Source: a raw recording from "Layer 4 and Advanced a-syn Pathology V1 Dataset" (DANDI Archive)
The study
Alpha-synuclein preformed fibrils, which seed Lewy-like aggregates, were injected into mouse primary visual cortex (V1), and neuronal calcium was imaged there in vivo: layer 4 at 3-6 months after injection, and other mice at a later stage.

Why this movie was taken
It is one of many runs collected to follow V1 activity; nobody chose it for what it shows. It is a spontaneous activity run, 3 months after injection, in live Scnn1a-Cre:GCaMP8s mouse 1459. The file does not say whether this mouse got fibrils or was a control. Two-photon imaging of GCaMP8s, mainly in layer 4 excitatory neurons; it brightens when they fire and does not label aggregates. Left: fluorescence, fixed contrast. Right: same field, rise above each pixel's 30th percentile in this clip (dF/F), black 0% to white +89%; fine speckle is noise, embossed edges are tissue motion. The clip covers 59.6 s (150 frames, 4 raw frames at 10 Hz averaged in each), from raw frames 2269-2868 of 3000. Frames were rigidly aligned (shifts up to 4 px) and smoothed; bleaching is uncorrected. Scale not recorded; the picture may be rotated or mirrored.

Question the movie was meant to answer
Which cells in this field change in brightness during a spontaneous run, when, and do they change separately or together?

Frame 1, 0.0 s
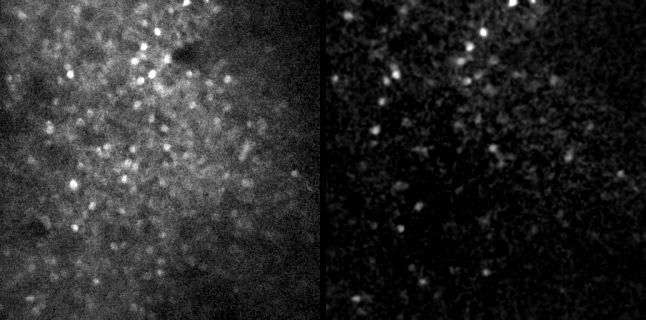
These are mainly excitatory layer 4 neurons of mouse V1, the cells that receive visual input from the thalamus, excite one another and pass activity on to other layers. When such a neuron spikes, calcium enters through voltage-gated channels and GCaMP8s brightens, then fades as calcium is cleared. The round spots are cell bodies, the haze between them is probably neuropil and out-of-focus cells, and the dark gap among the brightest somata is probably a blood vessel shadow. The run asks how this circuit behaves spontaneously, when thalamic drive, recurrent excitation and brain state shape firing. Fibril-seeded alpha-synuclein could disturb that balance, but aggregates are unlabelled and this mouse's treatment is unknown.

At the start, the population is sparsely active. Perhaps twenty somata stand clearly above their own baselines, several beside the vessel-like gap and others strung along one flank, while most neurons are near rest. The haze around the gap is mildly raised, by roughly 5-10%, while the far half of the field is at baseline; this could be local neuropil activity or a slight tilt of the focal plane. Some of the brightest somata in raw fluorescence barely register in dF/F, so their brightness probably reflects strong expression or raised resting calcium rather than a current transient. Because each frame averages 0.4 s and calcium outlasts spikes, shared brightness here does not yet establish synchronous firing.

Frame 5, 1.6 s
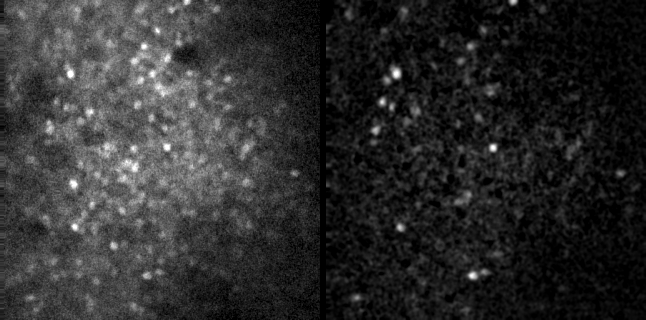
The layer 4 population does not brighten as one; different neurons rise and fall on their own schedules. Beside the vessel-like gap, one soma fades steadily from the start, while a close neighbour stays bright until 1.2 s and then drops. GCaMP8s in V1 neurons typically falls by half within about 0.15-0.25 s once a response ends (PMC10060165), so the slow fade probably reflects firing that tapers off. A central soma does the opposite, climbing over about 1.2 s and staying bright. GCaMP8s rises far faster than that after a single spike, so this cell was probably firing repeatedly. On the flank, one neuron brightens at 0.8 s and then fades, while a nearby cell remains high throughout.

The haze does not surge, but it shifts: it subsides around the vessel-like gap by 1.6 s as it rises by 6-9% in the opposite half of the field. At 1.6 s a soma far from the vessel lights up abruptly as several vessel-side cells dim. A moving or tilting focal plane could contribute to all of these changes.

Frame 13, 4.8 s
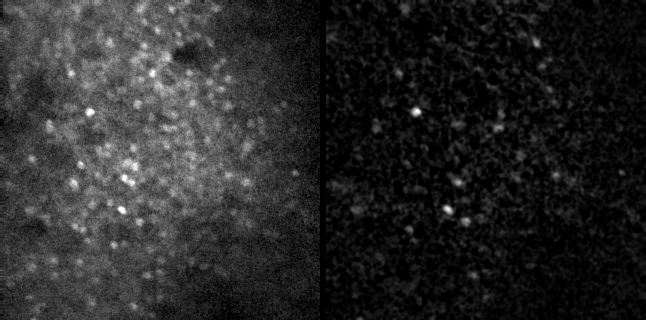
The active set of layer 4 neurons changes more at about 2-3 s than before, and probably not through firing alone. At 2.0 s haze brightens by up to 17% across the central and lower field with embossed edges, then subsides. Over the next second about thirty neurons, mostly in the vessel half, lose signal, while some twenty, mostly in the opposite half, gain it. The fine texture of quiet tissue has also changed and has not reverted by 4.8 s, so the focal plane probably moved or tilted.

Single cells still follow their own courses. The central soma that had climbed earlier weakens by 2.8 s and is near baseline by 4.8 s, while the brightest flank neuron fades more gradually. A soma far from the vessel peaks at 2.0 s and then decays over more than 2 s, slower than one GCaMP8s transient, so its firing probably tapered.

Two other neurons are bright by 2.8 s. One, below the central cluster, is strongest until 4.0 s and then weakens; the other, on the flank, stays bright to 4.8 s. Both probably kept firing, but their onsets coincide with the shift and cannot be dated. A neighbour of the first brightens only at about 4.4 s, which could reflect shared input or chance.

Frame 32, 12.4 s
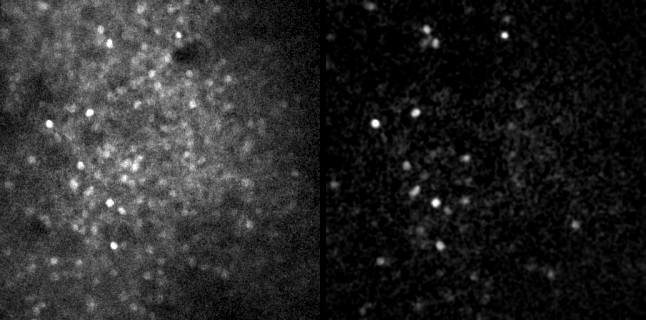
Layer 4 activity keeps changing hands, but some neurons now stay active much longer than others. The flank neuron that was bright by 2.8 s is still high at 12.4 s. A single GCaMP8s transient would not last nearly 10 s, so it probably fires repeatedly, although slow calcium clearance is possible. Below the central cluster, the earlier active cell drops to roughly half by 6.0-7.2 s and then flickers at a lower level to 12.4 s, probably from sparser firing. Its immediate neighbour is strongly bright by 8.8 s and remains so.

Two neurons on the vessel side of the field rise around 6.0-7.2 s and are near baseline by 12.4 s. Near the top edge, an adjacent pair brightens by 8.8 s, weakens at about 10.0 s and recovers by 11.2 s. Shared input could pair them, but so could a local focus shift. By 12.4 s the outermost flank cell has jumped sharply, and a soma beside the vessel-like gap has climbed since 10.0 s.

About nineteen cells are active together by 12 s against eleven at 6.0 s, but their staggered onsets suggest loosely overlapping bouts, not one synchronous event.

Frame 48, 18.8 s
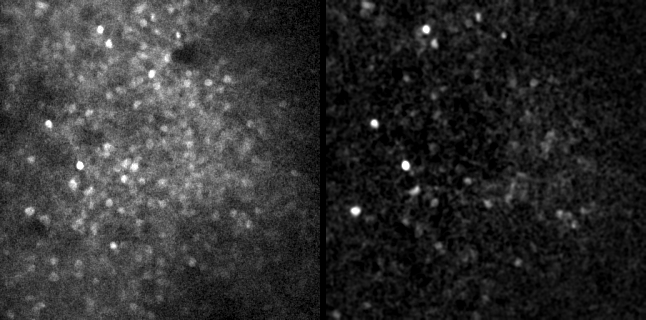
Layer 4 activity is still changing hands cell by cell, with long bouts in a few neurons and short ones in others. One flank cell, moderately active at 12.4 s, steps up at 14.0 s and stays bright from 15.2 to 18.8 s, and the outermost flank cell that had just jumped also remains high. Both are probably firing repeatedly. The strongly active cell below the central cluster instead declines over several seconds, which suggests waning firing rather than simple decay after one spike. A cell near it flares around 15.6 s and has mostly faded by 17.6 s.

The pair near the top edge now separates: one keeps strengthening while its neighbour weakens after 15.6 s, so shared drive or focus cannot explain all their activity. The vessel-side soma has partly faded. Around 17.6 s two scattered cells brighten briefly, and by 18.8 s a separate flank-side neuron has jumped abruptly. Faint haze on the vessel side at 18.8 s might be neuropil activity or a focus change, and no population burst accompanies it.

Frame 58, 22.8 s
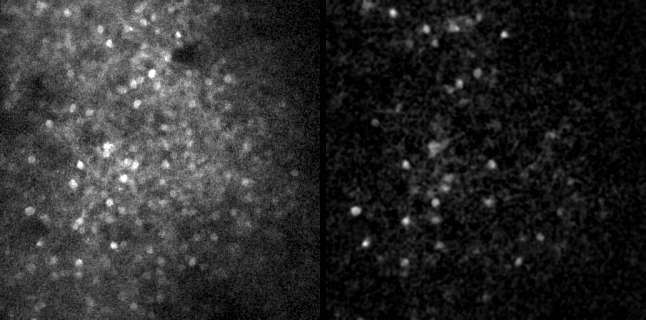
Layer 4 activity spreads from a few strongly active neurons to a larger set of moderately active ones. One flank cell that was bright at 18.8 s declines steadily, halving in about 2 s and keeping about a quarter of its signal at 22.8 s. GCaMP8s clears much faster than this, so its firing probably tapered off. The other strong flank cells and the brighter cell of the top-edge pair also dim, but the outermost flank cell partly recovers by 22.8 s and so has probably fired again.

Around 20.4-21.2 s several scattered neurons brighten within about a second, including a central soma and cells below it. Most remain visible at 22.8 s, so focus flicker alone is unlikely. Haze rises by about 7% across the field over the same second and only partly subsides by 21.6 s; this could mark brief shared input, though motion could add to it. Recruitment then continues: a soma by the vessel-like gap and another nearby rise by 21.6 s, and two more, near the top edge and on the lower flank, stand out by 22.8 s. This is looser than a synchronous burst, but more coordinated than before.

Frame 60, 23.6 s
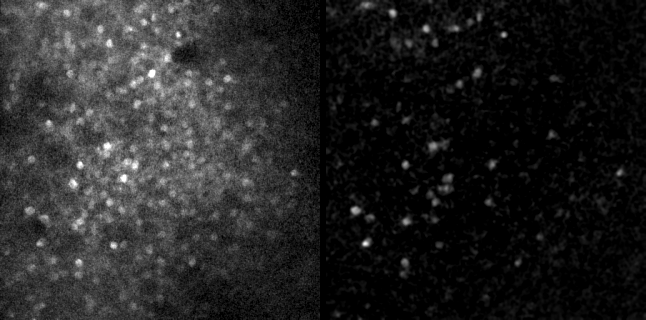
The looser recruitment of the last few seconds is now ebbing rather than growing into a population burst. Many of the moderately active neurons weaken together over 0.8 s: the central soma, the cells below it, the top-edge neuron beside the gap and several on the lower flank all lose signal. Falling firing followed by calcium clearance would do this. The haze between somata also drops by 23.6 s, so neuropil activity may be subsiding too, but a small focus shift could dim cells and background alike.

The decline is not uniform. A tight group of central neurons keeps its signal, and two outermost flank cells stay among the most active, so they are probably still firing. The lower of the two, already bright at 22.8 s, holds its level as most others fade, which a general loss of focus would not produce. At 23.6 s a neuron at the far vessel-side edge emerges from near baseline. It is seen raised in only one frame, so new firing is likely but unconfirmed.

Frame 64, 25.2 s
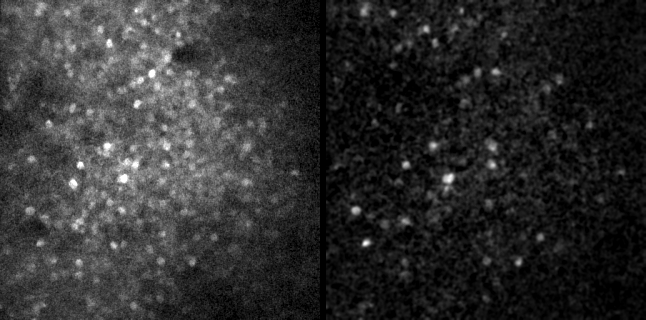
Layer 4 activity regroups around a few neurons after the earlier ebb. In the tight central group, one neuron climbs steadily from 24.0 to 25.2 s while cells just below it fade. The climb over more than a second suggests accumulating spikes, since GCaMP8s rises much faster than that to a single one. The lower of the two outermost flank cells stays strongly active, while the upper one dims to 24.4 s and recovers by 25.2 s, probably firing again. The far vessel-side cell stays raised at 24.0 s and fades over about a second, so its emergence at 23.6 s probably reflected real activity.

Toward the vessel side of the central group, one soma strengthens from 24.8 s and its neighbour appears at 25.2 s. A cell below the vessel-like gap also emerges by 24.8 s. Diffuse signal between somata rises gradually alongside these changes, which could be neuropil input recruiting some cells, although slow focus drift could also produce it. With other cells fading at the same time, this is not a population burst.

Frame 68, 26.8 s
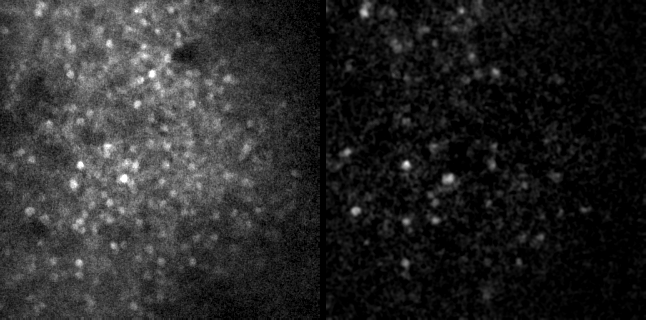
Layer 4 activity is handed on again, and several neurons complete short bouts while others start. The soma below the vessel-like gap keeps brightening to a peak at 26.0 s, then fades steadily to 26.8 s. This fits a short run of spikes followed by calcium clearance. Of the two cells on the vessel side of the central group, the lower weakens by 25.6 s and the upper only after 26.0 s, so their activity overlaps without matching. One of the two bright outermost flank cells falls almost to baseline by 26.4 s while the other stays raised.

On the flank side of the central group, a neuron loses nearly all its signal by 26.0 s, then brightens strongly by 26.8 s, probably because it fired again. The strongest central neuron stays active but dims slightly.

Haze between somata drops from about 26.4 s. This may be subsiding neuropil activity, though a focus shift is possible, and the opposing changes in single cells argue against focus alone.

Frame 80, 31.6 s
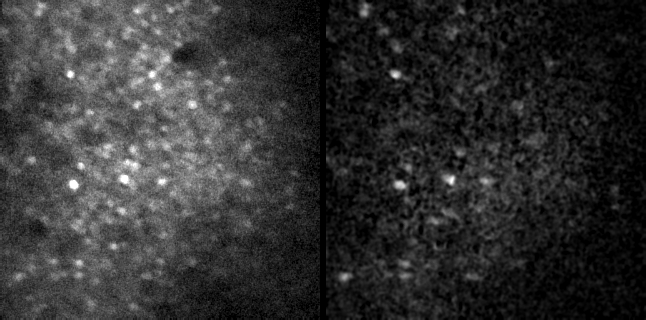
Layer 4 activity passes between close neighbours while one central neuron keeps going. The neuron on the flank side of the central group, which had just fired again, strengthens until about 29.2 s and then fades. The cell just below it rises from 29.2 s and has overtaken it by 30.8 s. Lower on that flank, another neuron peaks between 28.4 and 30.0 s and dims as its neighbour becomes visible. These handoffs could reflect shifting input or local inhibition, but two cases may be chance.

The strongest central neuron peaks around 28.4-29.2 s and stays raised, so it is probably still firing. The outermost flank cell fades by 29.2 s, whereas a neuron higher on the flank climbs over more than a second to a peak near 30.8 s.

At 31.6 s haze spreads and somata look stretched or replaced even in raw fluorescence. Tissue or focus movement explains this better than a population burst, so cells first appearing then cannot be counted as newly active.

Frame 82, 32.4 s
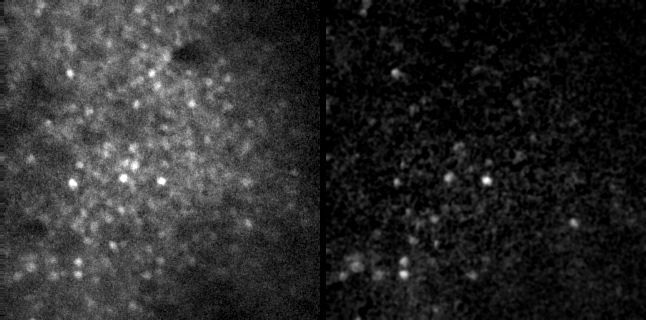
The layer 4 activity map is abruptly redrawn around the disturbed frame, and a lasting shift of the imaged plane probably explains much of it. Somata look compact again by 32.0 s and the haze is subsiding, but the field does not return to its earlier state: about twenty-five neurons, mostly in the vessel half, have lost signal, and about eighteen, mostly in the opposite half, have gained it. The fine texture of quiet tissue has changed too. Neurons slipping out of and into focus would do this; a population burst would not, since losses at least match gains.

A neuron on the vessel side of the central group, at baseline until 31.2 s, is strongly active by 32.0 s and stays so. The adjacent central neuron weakens over the same interval, and the bright flank cell level with them falls sharply. Their opposite changes could be new and ending firing, but neighbours at slightly different depths could also trade places this way. Just above the central group a compact soma is bright at 32.0 s and weak again at 32.4 s.

On the lower flank, two adjacent neurons stand out by 32.0 s and remain raised, several cells farther out join, and a distant, isolated cell climbs over both frames. Their onsets cannot be separated from the shift, while the higher flank neuron dims only gradually.

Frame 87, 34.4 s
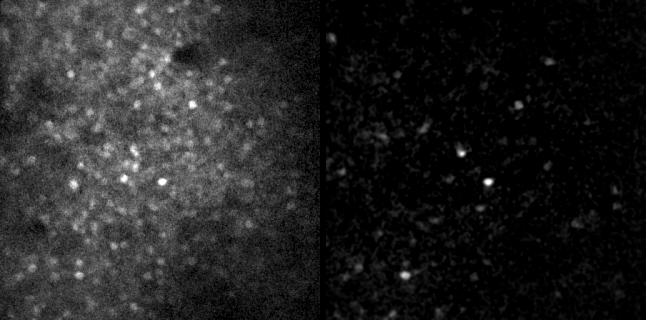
Layer 4 activity narrows to a few persistent neurons, then picks up new ones one at a time. The quiet tissue keeps the texture it took on at the movement just before, so the plane has not moved back and the cells lost then may still be firing out of view. The neuron on the vessel side of the central group dims at 32.8-33.2 s and is brighter again from 33.6 s. It has probably fired again, since clearance alone would only lower its calcium. The adjacent central neuron keeps fading and is weak by 34.4 s, and the higher flank neuron and the distant isolated cell also decline.

The lower-flank group comes apart: one of the adjacent pair stays strongly active while its partner weakens and the cells farther out decline more slowly. Any input they shared at 32.4 s therefore did not sustain them equally.

Just above the central group, the compact soma that was bright at 32.0 s brightens again at 34.0 s at the lower edge of a weak patch, probably because it fired again. A soma below the vessel-like gap rises at 33.6 s and another beside it at 34.0 s; both remain raised. These staggered onsets, without a neuropil surge, argue against a common burst.

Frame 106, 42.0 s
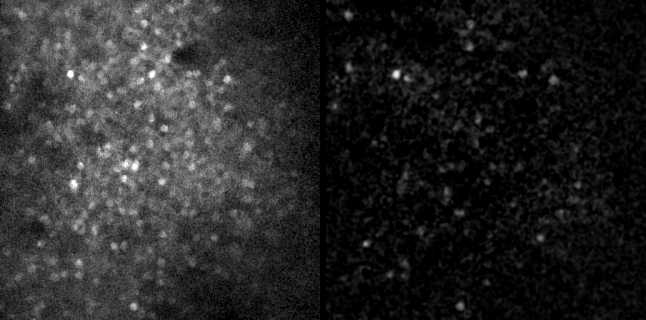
Layer 4 activity moves away from the persistent central neurons, thins out and then resumes elsewhere. The neuron on the vessel side of the central group stays strong to 35.6 s, then fades to a weak signal by 39.6 s. That slow decline suggests its firing tapered off, because GCaMP8s clears faster than this after a single spike. The cell above the central group fades sooner. By 36 s only about nine neurons stand out, and haze is about 5% below its usual level across the field.

Between 36.4 and 37.2 s, with the background still low, several scattered neurons brighten within about a second, including an outermost flank cell and one at the far lower edge; shared input or a small focus shift could do this. On the lower flank, the persistent neuron weakens by 36.8 s as its partner strengthens, so their activity overlaps without matching. One flank cell is strongest at 36.0-37.6 s. Another neuron, between the upper flank and the vessel, flares at 38.4 s and has mostly faded 1.2 s later.

From 38.8 to 40.0 s the haze is at its lowest yet, about 7% down, and few cells stand out. This fits a quiet network state, but slight defocus or bleaching could lower the background. Two upper-flank neighbours then trade prominence: one leads at 39.6 s, both are bright at 40.8 s, and the other dominates by 42.0 s. Repeated firing probably drives its climb. Weak cells emerging around the vessel-like gap at 42.0 s remain uncertain.

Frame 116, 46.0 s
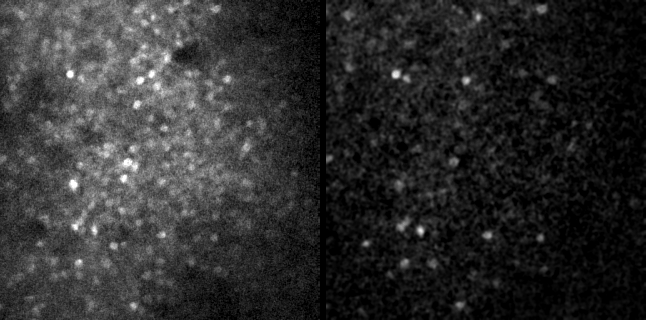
Layer 4 activity settles into one sustained bout on the upper flank while other neurons fire briefly around it. The neuron that dominated there at 42.0 s stays bright throughout, far longer than one GCaMP8s transient, so it is probably still firing repeatedly. Its neighbour strengthens by 43.2 s and weakens by 46.0 s, so the two overlap without sharing a time course.

At the outer edge of the lower flank, a cell that was already partly raised flares at 42.8-43.2 s and falls back to its earlier level over about 1.5 s, as a short burst on top of continuing activity would look. Another lower-flank neuron appears at 44.0 s, peaks by 44.8 s and stays raised. A soma near the vessel-like gap becomes active from 44.8 s. Two of the uncertain vessel-side cells at 42.0 s remain visible in several later frames, making real activity more likely.

At 46.0 s haze rises across the field, most around the vessel-like gap and upper flank, as several scattered somata emerge. Shared input could recruit them, but a focus shift is equally plausible.

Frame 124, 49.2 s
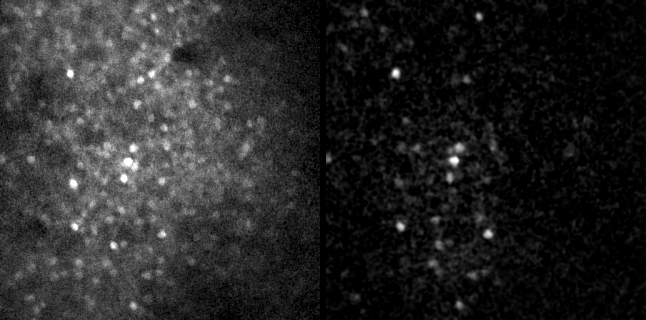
A small central group of layer 4 neurons becomes active cell by cell while the upper-flank bout continues and the wider population briefly brightens. The middle neuron, weakly raised at 46.0 s, climbs through 47.6 s to its strongest at 49.2 s. The one below appears by 47.2 s, peaks at 47.6 s and then dims, and the one above is faint at 48.0 s but bright by 48.8 s. Shared or recurrent input could recruit such neighbours, but their different time courses argue against a common burst.

On the lower flank, the cell active since 44.0 s fades while its neighbour becomes strong by 48.0 s. A more central lower neuron jumps at 46.4 s, decays and recovers by 49.2 s, so it has probably fired again. A vessel-side neuron peaks at 47.2 s and fades.

At 47.6 s haze reaches one of its highest levels so far, about 9% up, and by 48.0 s about thirty neurons are raised, roughly twice the number at 46.8 s. Both subside within a second, the haze mainly on the vessel side. A short shared drive would do this, and it is the widest brief rise so far, but most cells are only weakly raised and a focus or tilt change could add to it.

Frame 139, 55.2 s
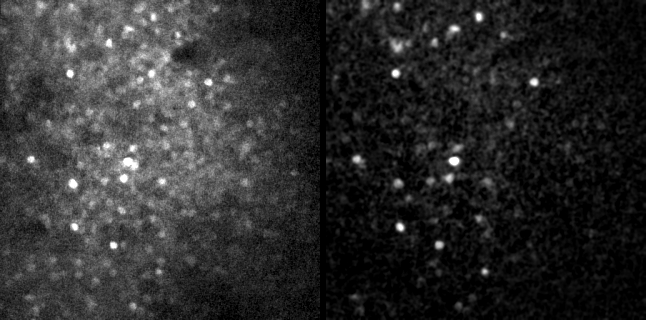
Layer 4 activity dips in the central and upper-flank cells, then returns there as new neurons join. At 49.6 s a lower-flank neuron and one near the top edge, far apart, jump in the same 0.4 s and both hold their level for seconds, so they probably started sustained firing together, by shared input or by chance. The middle central neuron falls to about half by 51.2-52.0 s, then is fully bright again at 52.4 s and stays so. Its return within one frame points to a second bout of firing. The upper-flank neuron follows a similar dip but recovers more slowly, regaining full brightness only by 55.2 s. Its long bout was therefore not steady.

Two lower-flank neurons, including the one that jumped, stay active through this lull. A uniform loss of focus is thus unlikely, although tilt could contribute.

Recruitment then builds near the top edge: one soma is visible by 52.0 s, another recovers from about 53 s, and others strengthen by 54.4-55.2 s. A neuron beyond the vessel-like gap, near baseline at 53.2 s, is strongly active at 54.4 s, probably from a rapid spike burst. These clustered but staggered rises could reflect shared input or a change in brain state, but most neurons remain quiet.

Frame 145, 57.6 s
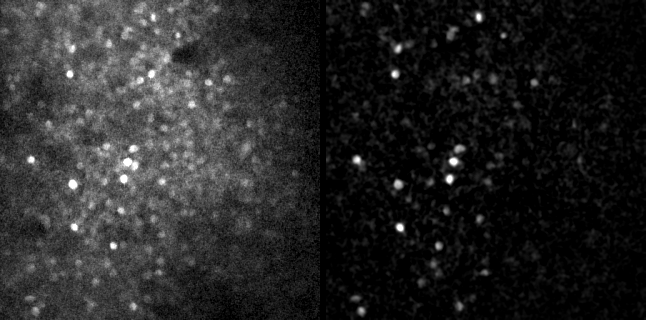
Layer 4 activity concentrates in the central group while recruitment near the top edge mostly ebbs. The middle central neuron stays strong, and the one below it brightens sharply between 55.2 and 56.0 s and remains high, probably because its firing increased. The upper one is raised too and strengthens more modestly. All three are now active together, but their different onsets fit shared or recurrent drive better than a common burst. On the flank, the outermost cell also climbs to a peak near 56.8 s.

The neuron beyond the vessel-like gap loses about two fifths of its signal by 56.0-56.4 s, then declines slowly and stays about half raised. Calcium clearance alone would have been quicker, so its firing probably tapered rather than stopped.

Several top-edge neurons also fade, while one there and the upper-flank neuron stay bright, so the earlier clustered rise did not become sustained population recruitment. A neuron at the far lower edge emerges by 56.0 s and persists as two lower-flank cells weaken. Diffuse signal falls by 57.6 s, from subsiding neuropil activity or a focus shift.

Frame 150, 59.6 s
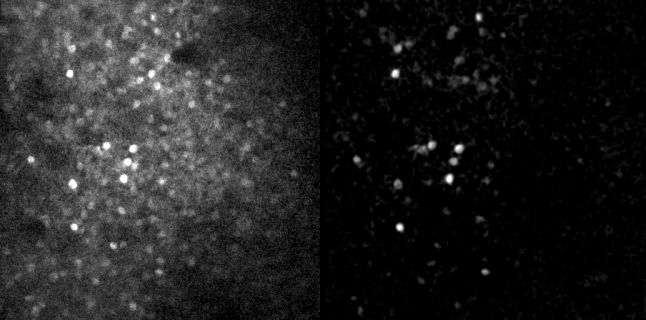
The central layer 4 group stays active but shifts its balance and gains a neighbour. The middle neuron, still strong at 58.8 s, weakens by 59.6 s as the upper one reaches its brightest and the lower one remains strong. On the group's flank side, a faint patch at 58.8 s gives way to a compact, bright soma by 59.2 s that persists, so a neighbouring neuron has probably begun firing. Recurrent or shared input could recruit it, though a focus shift could contribute.

Elsewhere the outermost flank cell fades after 58.0 s, more slowly than calcium clearance alone, so its firing is probably tapering, and cells at the far lower edge also ebb. A brief dimming of most active cells and background at 58.4 s is probably focus movement, since several recover together.

Across this clip, neurons mostly change separately: the average correlation between active cells is only about 0.02. That is still slightly above chance, and nearby cells are no more correlated than chance, so coordination is weak and not clearly local. Some of it, especially the large exchanges of cells near 2-3 s and 31-32 s, coincides with movement of the imaged plane. Without knowing the treatment, none of this can be attributed to alpha-synuclein.

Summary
Layer 4 excitatory neurons in V1 combine thalamic input with recurrent excitation. When they spike, calcium enters and GCaMP8s brightens, then dims as calcium is cleared. In this spontaneous run, activity was sparse and kept changing hands. At 0.0 s perhaps twenty somata stood above baseline. Around 2-3 s many faded and others appeared, as the imaged plane probably shifted. Some bouts were short, while one flank neuron stayed bright from 2.8 to 12.4 s, probably through repeated firing. At 18.8 s a few flank cells dominated. Around 20.4-22.8 s more neurons became moderately active, then many weakened by 23.6 s. At 31-32 s a second, lasting plane shift coincided with the other large exchange of cells. Activity and background were lowest around 36-40 s, and an upper-flank bout followed from about 41 s. From 46 s a central group was recruited one cell at a time, with a wide but weak brightening at 47.6-48.0 s. The group dipped near 52 s, then all three members were strongly active by 56-57.6 s, joined by a neighbour at 59.2 s. No strong population burst was seen.

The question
The movie answers this partly. Individual somata scattered through the field clearly change, and they mostly do so separately: across about 100 cells with clear signals, the average pairwise correlation is 0.02. That is small but above the roughly zero expected if the same traces are shifted at random, and the summed activity fluctuates about three times more in variance than in shifted data, so there is weak togetherness. It shows at 20.4-22.8 s, 47.6-48.0 s and 54-57 s. Nearby cells are no more correlated than chance. Two of the largest changes, near 2-3 s and 31-32 s, are exchanges, with cells lost mainly in the vessel half and gained in the other half while quiet tissue also changes, so they probably reflect plane movement more than firing. Timing finer than 0.4 s cannot be judged. A cell active for most of the clip would raise its own baseline and be missed. Treatment effects cannot be addressed.

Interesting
1. The same neurons return. The upper-flank cell is bright at 0.0, 31.6, 46.0 and 59.6 s, and a lower-flank cell at 0.0 and 59.6 s. This could reflect higher excitability or stronger input, or the cell coming back into focus. Recurrence of the signal is fairly certain, its cause is not. Testing: rank cells by event rate across runs with depth tracked by a structural marker, then record their membrane potential.

2. Neighbouring central neurons become active in staggered order (46-59.6 s). They may share input or excite one another, but nearby cells in general show no excess correlation here. Confidence is moderate for the overlap, low for connection. Testing: compare correlation with distance in longer runs after motion and neuropil correction, then stimulate one cell optogenetically while imaging the others.

3. Some bouts last many seconds, although GCaMP8s in V1 typically halves within about 0.15-0.25 s after a response ends (PMC10060165). Each cell's largest event lasts a median of 4.0 s at half height here, against about 2 s in four other clips of the dataset, two from this mouse (one of them another spontaneous run). Sustained drive, brain state, slow calcium clearance or slow depth drift could explain this. Long duration is fairly certain, repeated firing is probable. Testing: combine imaging with cell-attached recording and depth tracking, and follow pupil and locomotion; compare bout length between fibril-injected and control mice. In another fibril model, layer 2/3 of somatosensory cortex nine months after striatal injection showed more spontaneous activity and synchrony (PMC8643497), so both are worth measuring.

